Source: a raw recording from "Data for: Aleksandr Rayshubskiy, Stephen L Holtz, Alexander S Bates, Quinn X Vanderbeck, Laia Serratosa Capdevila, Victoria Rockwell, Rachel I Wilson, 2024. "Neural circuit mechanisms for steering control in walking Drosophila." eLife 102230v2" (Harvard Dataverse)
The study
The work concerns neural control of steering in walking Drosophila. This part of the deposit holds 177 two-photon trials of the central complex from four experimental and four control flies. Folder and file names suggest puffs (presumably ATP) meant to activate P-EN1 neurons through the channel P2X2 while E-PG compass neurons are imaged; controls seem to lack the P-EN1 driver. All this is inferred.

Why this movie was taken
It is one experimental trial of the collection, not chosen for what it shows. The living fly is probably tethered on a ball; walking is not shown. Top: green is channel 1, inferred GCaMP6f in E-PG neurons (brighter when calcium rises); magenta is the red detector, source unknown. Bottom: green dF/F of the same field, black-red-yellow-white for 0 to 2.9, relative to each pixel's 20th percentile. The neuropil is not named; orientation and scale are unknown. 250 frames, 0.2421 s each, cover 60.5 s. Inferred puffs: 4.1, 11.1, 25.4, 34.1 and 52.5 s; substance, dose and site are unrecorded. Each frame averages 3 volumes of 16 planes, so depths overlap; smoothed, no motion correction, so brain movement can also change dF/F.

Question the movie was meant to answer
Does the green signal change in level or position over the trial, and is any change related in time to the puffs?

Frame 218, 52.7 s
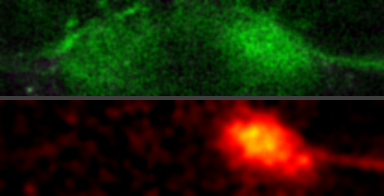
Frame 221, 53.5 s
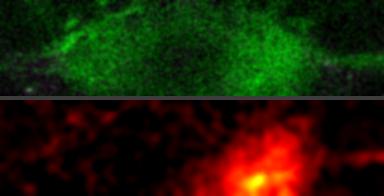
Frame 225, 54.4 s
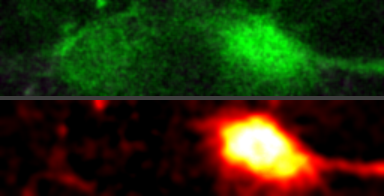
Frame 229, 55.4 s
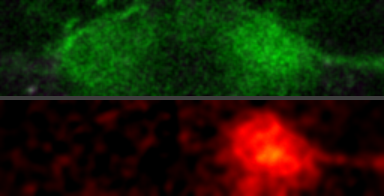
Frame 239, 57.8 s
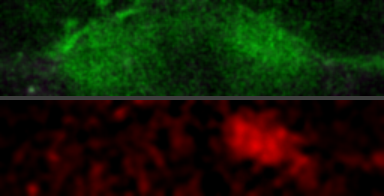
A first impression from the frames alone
The displaced bump returns within about a second and re-forms stronger than before the puff. Seen: the mid-flank bump was ebbing to about 1.7 at 52.7 s; activity moved to the border by 53.2 to 53.5 s, became diffuse at 53.9 s, then the old sector clipped above 2.9 by 54.4 s. Inference: release of the old sector from inhibition, a visual or memory signal restoring heading, or a corrective turn. Simple persistence of a weakened bump would not predict a larger amplitude. The earlier bump was already declining for its own reasons and brain movement occurs at 54.4 s, so the overshoot rests on one event.

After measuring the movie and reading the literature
Shoved fly compass signal snaps back, briefly brighter
After one puff pushed a fly's compass signal to a new place, the signal re-formed at its old place within about two seconds, and for under a second it was brighter than just before the puff but no brighter than its own peaks earlier in the same minute.

The fly's compass neurons hold one patch of activity, the bump, whose position stands for heading. In this trial a bump had sat on the right flank since about 47 s and was already fading when the fifth puff came at 52.5 s. Activity moved to the lower border, weakened, and by 54.2-54.5 s was back on the flank in nearly the same shape (map correlation 0.92-0.98). The return peak was 2.57 against 1.28 just before the puff. The first reader's observation is confirmed as one event.

What speaks against a wider claim comes first. Of five puffs that caught a clear bump in three flies, only this one showed a return with gain. The excess lasted 0.7 s, and the same bump had reached 2.56 six seconds earlier. The comparison point was the bottom of a decline: with a 2 s baseline the gain is 1.6x, which 5% of unpuffed samples in this movie and 18% in fly 17 also reach. With the 0.7 s baseline it does exceed all shams here. The controls opened show too little bump to test it. Ball rotation, which would show a turn, is not in the movie.

Imaging faults are unlikely. A 2-pixel shift coincides with the peak and rises also accompany jerks at 23.0 and 56.4 s. Yet correcting the shift leaves the peak unchanged, imposed shifts change little, shift and signal are uncorrelated over the trial, the opposite flank stays flat and the axon tract brightens too. Frames pool three volumes and 16 planes, which blurs how the bump moved. A cross-fade between two places fits the return as well as travel does, so the path cannot be read from this movie.

The source paper accounts for the return. It reports that P-EN1 stimulation makes the bump jump, that a compensatory turn follows, usually 1.0-1.5 s later, and that the bump returns in 40% of analysed trials. The delay here, 1.0-1.45 s, fits. Captions of Fig 4A, C and E indicate that such returns are drawn and plotted. Amplitude on return is not mentioned in the parts I read, but Turner-Evans and colleagues showed that bump amplitude rises with turning speed, a natural source for much of a brief gain.

The turn is inferred, and I put the compensatory-turn account at about 55%. Coincidental fluctuation (25%) is the main rival; restoration without a turn (17%) is untested. What is left as new is a single brief excess within the bump's own range. The deposit's walking data, with all puffs on a held bump, would decide whether anything remains once turning speed is accounted for.

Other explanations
1) Coincidental spontaneous change of bump position and amplitude, 25%. For: with a 2 s baseline, gains of 1.6x or more occur in 5% of unpuffed samples here and 18% in fly 17; unpuffed rises of 1.0-2.1 dF/F in 0.73 s occur in all four puff movies, against 1.95 here; in the paper's controls, jumped bumps returned 35% of the time. Against: with the 0.7 s baseline 1.8x exceeds the sham maximum of 1.65 (22 overlapping samples), and no sham there combined a dip with a return of 1.2x. Samples overlap, so these are descriptive. 
2) Release of the old sector from inhibition, or restoration by visual or memory input without a turn, 17%. For: cross-fade between two places fits the return; old sector never fell to zero (0.50). Against: no such gain at 4 of 5 puffs on a bump. Untested: walking and visual scene unavailable. 
3) Brain movement, depth change, saturation or display, 3%. For: a 2 px shift coincides with the peak, and rises also accompany jerks at 23.0 and 56.4 s. Against: shift correction, imposed shifts, no overall correlation, flat opposite flank. The red detector is too dim to exclude a small depth contribution.

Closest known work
Nearest: PMC12279373 (opened, parts read), the same experiment with the same jump and return; amplitude on return is not discussed in the passages read. PMC5440168 Turner-Evans 2017 (opened, passages read): E-PG and P-EN bump amplitude, not width, grows with rotational velocity; natural turns, no evoked jump. PMC10881393 (opened, passages read): virtual 90-degree rotations followed by corrective turns to the earlier heading; different perturbation. PMC10881397 (search abstract only): correction of deviations from goal. PMC12321575 (search abstract only): informative cues give a higher, narrower bump. Green et al. 2019, cited by the source for jump and compensatory turn, was not found in searches and not opened. Left as new: only the brief amplitude excess on return, one event, within the movie's own range.

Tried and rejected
Motion as the main cause: registration, shift correction, imposed shifts and shift-ROI correlation - rejected. Saturation or clipping - rejected. Generality of the gain - came out against it, 1 of 5. Travel around the ring versus cross-fade - tested, not separable; my earlier reading that the bump passed through intermediate sectors is withdrawn as evidence. Sham comparison depends on baseline: exceptional with 0.7 s, not with 2 s. Fly 17 ratio of 1.26 (1.89 with a 2 s baseline) set aside as evoked activity, not a return. Averaging: each frame pools 3 volumes and 16 planes, with spatial smoothing and GCaMP decay, so depths overlap and fast movement is blurred; this could make a jump look like a glide or the reverse, but is unlikely to create the 2-fold rise. The lower ring is cropped, so border amplitude and any activity outside the field are unknown.

